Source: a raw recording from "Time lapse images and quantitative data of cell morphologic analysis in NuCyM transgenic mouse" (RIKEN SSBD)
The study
NuCyM is a genetically encoded morphology marker: mCherry labels nuclei (histone H1) and plasma membranes (KRas CAAX); iRFP labels cytoplasm but was not imaged here. The collection holds two-photon recordings of one transgenic mouse liver and two MDCK (dog kidney epithelial) cysts.

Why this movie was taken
It is one of the two cysts, living in 3D gel, no treatment recorded; the specific purpose is not stated. Left (grey) and right (magenta): mCherry. Right, green: sum of two cytoplasmic channels, inferred to be CFP and YFP of an ERK FRET sensor; it shows sensor location, not ERK activity. Frames are at 0, 3 h 39 min and 16 h 22 min (first, second, fifth); the third and fourth are black because no images exist. Each panel is 73 µm wide (0.142 µm per pixel), a smoothed mean of three mid-cyst planes 2 µm apart. That all visits show the same cyst is inferred from file names. Cells cannot be tracked across gaps; visits are unregistered, and focus and laser power differed. The first two visits were rescaled from higher zoom and padded with black.

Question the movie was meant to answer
None is stated; a neutral one is, how do the cyst's overall form and its cells' shapes and arrangement compare between visits?

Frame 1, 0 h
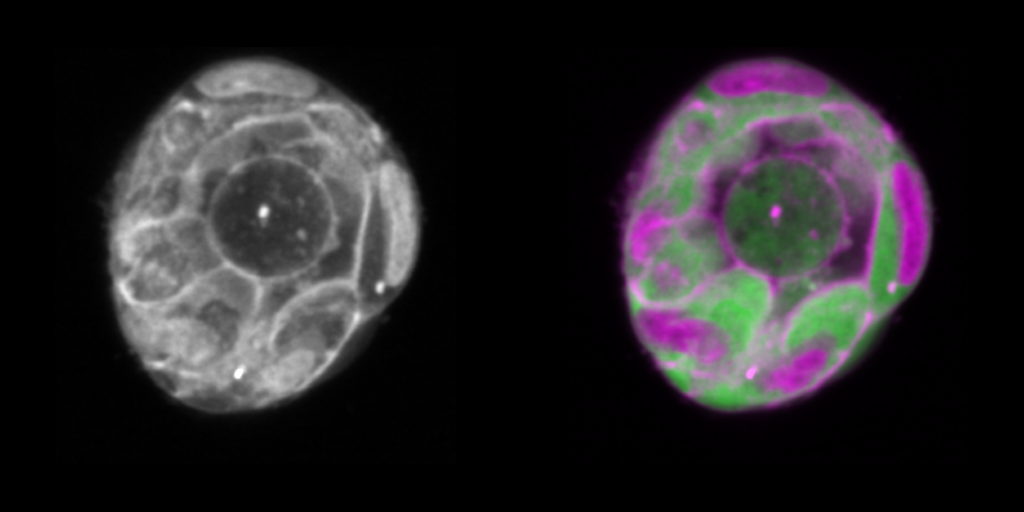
This is a cyst of MDCK kidney epithelial cells in 3D gel. In a mature MDCK cyst, one layer of cells typically surrounds a fluid-filled lumen: apical membranes face the lumen, basal surfaces grip the matrix, and junctions seal neighbours together. Ion transport draws water inward, while division and cell loss remodel the wall. mCherry marks nuclei through histone H1 and cell borders through KRas CAAX; the sensor fills cytoplasm and looks sparse in most clear nuclei, so it marks cell bodies here, not ERK activity. The later visits allow form and cell arrangement to be compared.

At this visit the cyst, roughly 46 by 52 µm, is closed but irregular. Some wall cells are stretched thin along the outer surface, with long flattened nuclei, whereas others bulge inward as domes with nuclei near the matrix side. Cells on one flank appear crowded or overlapping, so the wall is not a uniform columnar layer.

Sensor-poor spaces, probably lumen, partly surround a membrane-bounded sphere about 18 µm across. Its weak sensor signal, bright mCherry speck and lack of a normal nucleus suggest a swollen, dying or shed cell, with the speck perhaps condensed chromatin or membrane debris. A large vacuole or a separate lumen compartment remains possible.

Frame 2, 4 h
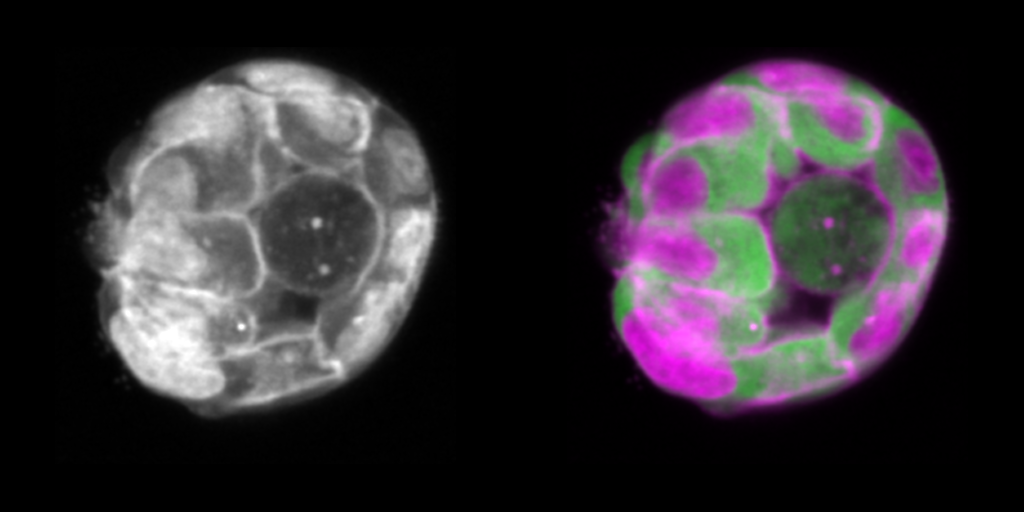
The cyst has kept its closed form and nearly the same size, about 49 by 53 µm, so this interval shows neither collapse nor marked lumen expansion. The wall is still uneven: tall cells bulge inward on one flank, with nuclei toward the matrix, while the opposite flank is thinner. Sensor-poor lumen now appears as narrow clefts and one pocket. The cells may have rearranged or rounded up, but a rotated cyst or different focal plane could equally explain the new nuclear pattern.

The sphere, presumably the same one, remains about 18 µm wide and still lacks a normal nucleus. Its weak sensor signal exceeds that of the adjoining lumen pocket, with no obvious cytoplasmic rim between them, which favours a swollen or dead cell retaining some protein over a vacuole or lumen compartment. Two mCherry specks are now prominent inside, perhaps chromatin or membrane remnants. Its persistence suggests slow clearance rather than rapid fragmentation. Fuzzy mCherry material along the outer surface may be basal protrusions or shed membrane.

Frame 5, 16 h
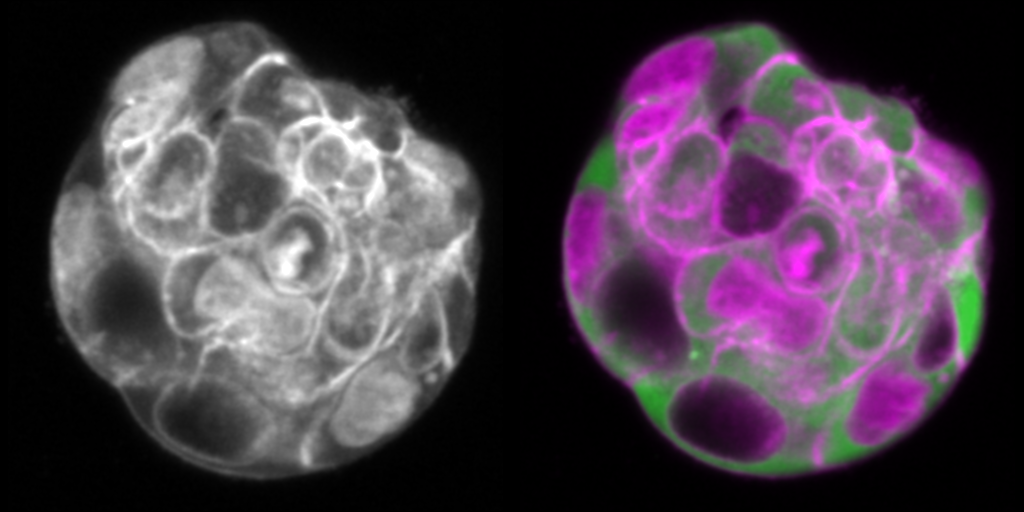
The cyst has enlarged and become a crowded mass in this plane instead of opening into one lumen. It now measures about 60 by 66 µm, roughly 1.5 times the previous cross-section, and has a lobed outline. A shift in focal plane alone is unlikely to explain this much growth, which probably combines cell division, cell swelling and fluid uptake, although no division is visible. One interior cell shows a constricted, two-lobed nuclear region about 20 µm long with no cytoplasm between the lobes: perhaps one misshapen nucleus, a binucleate cell or two overlapping nuclei.

Flattened cells still line much of the outside, but the interior is packed with rounded, membrane-bounded bodies, some nested inside others. One, about 12 µm across, holds a compact, irregular mCherry mass within two membranes that are concentric around much of it. This suggests a dying cell with condensed chromatin, perhaps engulfed by a neighbour; mitosis fits less well.

Several cavities hold little or no sensor. The two large ones near the outer wall, about 14 to 15 µm long, may be fluid-filled vacuoles or small separate lumens. The angular central one, about 12 µm across, keeps slightly more sensor and faint granular mCherry, so it could be a lumen remnant with debris or the remains of a dead cell. Shed cells or disturbed polarity could produce this filling. The earlier sphere is unrecognisable, so its clearance remains unproven.

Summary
MDCK cells in gel normally build a closed cyst: one polarised layer seals around a lumen, pumps in ions and water follows. Growth and form then depend on division, fluid pressure and removal of dying cells.

At 0 h this cyst was closed but uneven, about 46 by 52 µm, with thin stretched cells beside cells doming inward. Its lumen space was partly occupied by an 18 µm sphere with weak sensor signal and no normal nucleus, probably a swollen or dying cell. At 3 h 39 min the cyst was only slightly larger, and a similar sphere remained beside narrow lumen clefts.

By 16 h 22 min the cyst reached about 60 by 66 µm. Flattened cells still lined much of its outside, but rounded, sometimes nested bodies crowded the interior, and several sensor-poor cavities had appeared. Division, swelling and fluid uptake may all have contributed to growth. The images show neither a division nor the events of the 13-hour gap.

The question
The movie answers partly. The frames at 0 h and 3 h 39 min show the same general form: closed, similar in size (cross-section about 12% larger at the second), with an uneven wall around a small, partly occupied lumen. The frame at 16 h 22 min differs clearly: the cross-section is about 1.5 times that at 3 h 39 min and 1.7 times that at 0 h, the outline is lobed, and packed bodies and separate cavities replace the single lumen region. The other cyst in the collection also grew about 1.5-fold from its first to its last visit but kept one wide lumen, so growth alone does not account for the filled interior here.

Cell shapes were mixed throughout, from flattened to domed, with rounded internal bodies prominent only at the last visit. The nuclear rearrangement between the first two visits could reflect rotation or focus. With one such cyst, three visits and no tracking, neither the cause nor individual cell fates can be determined.

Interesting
1. At 16 h 22 min, a compact mCherry mass lies inside two largely concentric membranes. A neighbour may have engulfed a dying cell, or been invaded by a live one (entosis). Engulfment is moderately likely; a metaphase cell in the other cyst is larger, about 16 µm, with an ordered chromosome plate, so mitosis fits less well. Full z-stacks with caspase, phosphatidylserine and lysosome reporters would separate these.

2. Large sensor-poor cavities sit near the outer wall at 16 h 22 min, at least one with thin cytoplasm outside it. They could be swollen vacuoles, from stress or imaging damage, or extra lumens. Multiple lumens can be a normal passing stage in MDCK cysts, later fusing into one (PMC12238380), while gene knockdowns that disturb cyst formation give several lumens or lumens filled with cells (PMC4303893). I cannot choose confidently. Podocalyxin and ZO-1 staining would identify lumens, fluid-phase dextran would test for endocytic origin, and unimaged cysts would control for light damage.

3. A similar sphere, presumably the same one, appears at 0 h and 3 h 39 min and keeps weak sensor signal. A swollen cell with a still-sealed membrane could persist this way, delaying lumen clearance. This is plausible, but identity is inferred. Continuous imaging with a membrane-impermeant dye able to reach the lumen would test its integrity and fate.

